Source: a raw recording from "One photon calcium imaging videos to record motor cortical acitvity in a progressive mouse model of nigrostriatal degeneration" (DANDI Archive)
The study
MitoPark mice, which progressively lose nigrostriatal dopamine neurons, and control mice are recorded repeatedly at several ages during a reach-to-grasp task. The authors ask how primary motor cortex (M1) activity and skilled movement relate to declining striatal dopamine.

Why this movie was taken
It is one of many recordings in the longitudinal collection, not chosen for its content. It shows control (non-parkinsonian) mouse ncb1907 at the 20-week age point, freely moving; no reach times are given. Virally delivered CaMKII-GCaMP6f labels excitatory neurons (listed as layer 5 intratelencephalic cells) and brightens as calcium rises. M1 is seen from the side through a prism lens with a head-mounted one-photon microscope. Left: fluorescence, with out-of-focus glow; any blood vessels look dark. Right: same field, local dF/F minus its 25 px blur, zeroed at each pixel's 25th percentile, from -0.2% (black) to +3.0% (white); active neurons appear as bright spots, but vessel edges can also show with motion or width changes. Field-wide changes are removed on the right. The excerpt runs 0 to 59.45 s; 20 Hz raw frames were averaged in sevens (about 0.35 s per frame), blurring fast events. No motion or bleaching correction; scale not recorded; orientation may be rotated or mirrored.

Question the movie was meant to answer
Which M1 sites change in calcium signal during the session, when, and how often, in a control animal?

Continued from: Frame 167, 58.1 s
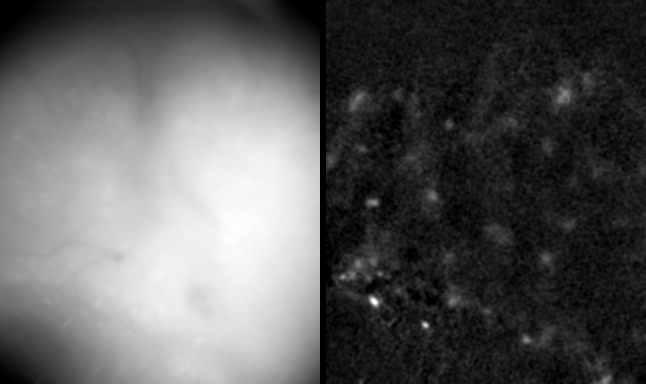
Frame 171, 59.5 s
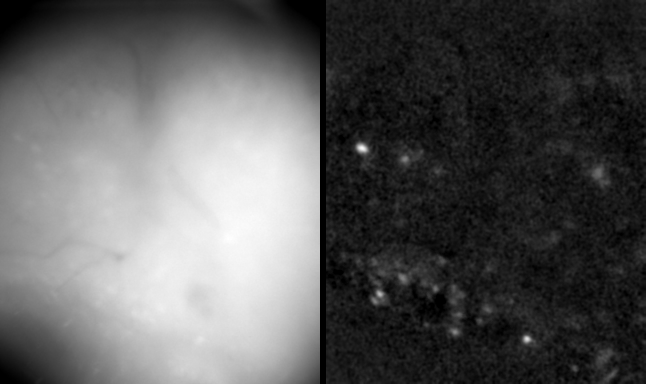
M1 activity ends in its usual small-group mode, with one scattered set of neurons falling quiet while another takes over. Most sites around the large vessel fade by 58.8 s. One of the two leading band cells weakens from 58.4 s, while the other holds until then before dimming, so their spike trains probably end separately.

Well above the branching vessel, the isolated cell that flared at 56.7 s and had faded almost to baseline by 58.4 s brightens again from 58.8 s and becomes the strongest by 59.5 s, with a matching raw-fluorescence point. This stepwise rise suggests repeated spikes adding calcium, and shows the same neuron rejoining the active set within about two seconds. Beside it, a diffuse glow sharpens into a compact spot, perhaps a soma emerging from out-of-focus signal. A far-side cell and a band cell farther along also brighten over 58.8-59.1 s, possibly through shared input.

The large vessel's edge shows at 58.4-59.1 s and fades while these cells stay bright, so movement hardly explains them. Dark patches leave weaker band changes uncertain, and no behaviour links this turnover to reaching.

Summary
M1 excitatory neurons in this control mouse work mostly as a changing set of small active groups, interrupted by two wide recruitments. When a cell fires, calcium enters and GCaMP6f brightens; when firing eases, calcium is cleared and the signal fades. Activity begins mainly in the oblique band (0.0 s), drains within two seconds, then passes among band cells and scattered somata. A round soma above the band rises from about 13 s, peaks near 16.4 s and fades over several seconds, probably through repeated, then tapering, spikes. Tissue movement obscures much of the map at 24.8-25.5 s. A group of band cells rises by 26.9 s, and recruitment widens from 28.3 s to about 40 active sites at 29.7 s, before cells drop out one by one after 31.8 s. Activity moves to an upper group around 36.0 s and a far-end band pair at 42.0 s, almost stops at 44.1 s, then reaches a far-side cell at 44.8 s. The second wide recruitment peaks at 49.7 s, again with about 40 sites, while the raw fluorescence of the whole field rises by more than 2%. It collapses within about two seconds, some band cells firing on longest. Small-group turnover continues to 59.5 s. Shared input could explain the overlaps, but its source is not shown.

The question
The movie answers where and when well, and how often approximately. About 150 compact sites can be separated. With a local rise of about 1.1% as the threshold, roughly 130 become active at least once in the minute and about 70 more than once; 57 still repeat when onsets during tissue shifts are left out. The median episode lasts about 1.8 s. One isolated upper cell is active in about ten episodes, from 0.0 s to 59.5 s, whereas the round soma has one long episode and only one brief earlier one. These are site counts, not spike rates: neighbouring sites share scattered light, averaging hides brief events, most single spikes are missed in population imaging (two-photon work, PMC8060029), and movement (24.8, 36.0, 55.3 s) disrupts weak band signals. No reach times or MitoPark comparison are shown, so activity cannot be tied to reaching or dopamine.

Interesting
1. The two wide recruitments are larger than independent cells would produce: 27-28 sites are in an episode together, against 24 or fewer in 99% of time-shuffled versions. They do not reliably follow tissue movement: the first had begun by 28.3 s, before its vessel edges, the second came without edges, and shifts at 42.7 and 55.3 s were followed by less activity. The same shuffle did not reveal such joint recruitment in one-minute clips from two other control recordings, one of them this mouse at 14 weeks. Shared input is likely, confidence moderate; its link to an action is unknown. Alignment to video and reach times would test it.

2. Neighbouring cells often rise together but end separately, as in the close band pair at 46.5-48.3 s, and sites at such spacing are only weakly correlated (median about 0.2). The edge pair is an exception, correlating at about 0.9, so its two spots may belong to one neuron. Confidence is moderate for separate timing, low for cause. Two-photon imaging with demixed traces, then patterned stimulation of inputs, could test it.

3. Some somata fade over seconds, notably the round soma after 16.8 s, while others drop quickly. Tapering spikes, large calcium loads or differing indicator levels could explain this. Confidence is moderate for the difference, low for mechanism. Simultaneous cell-attached recording and imaging would separate firing from clearance.

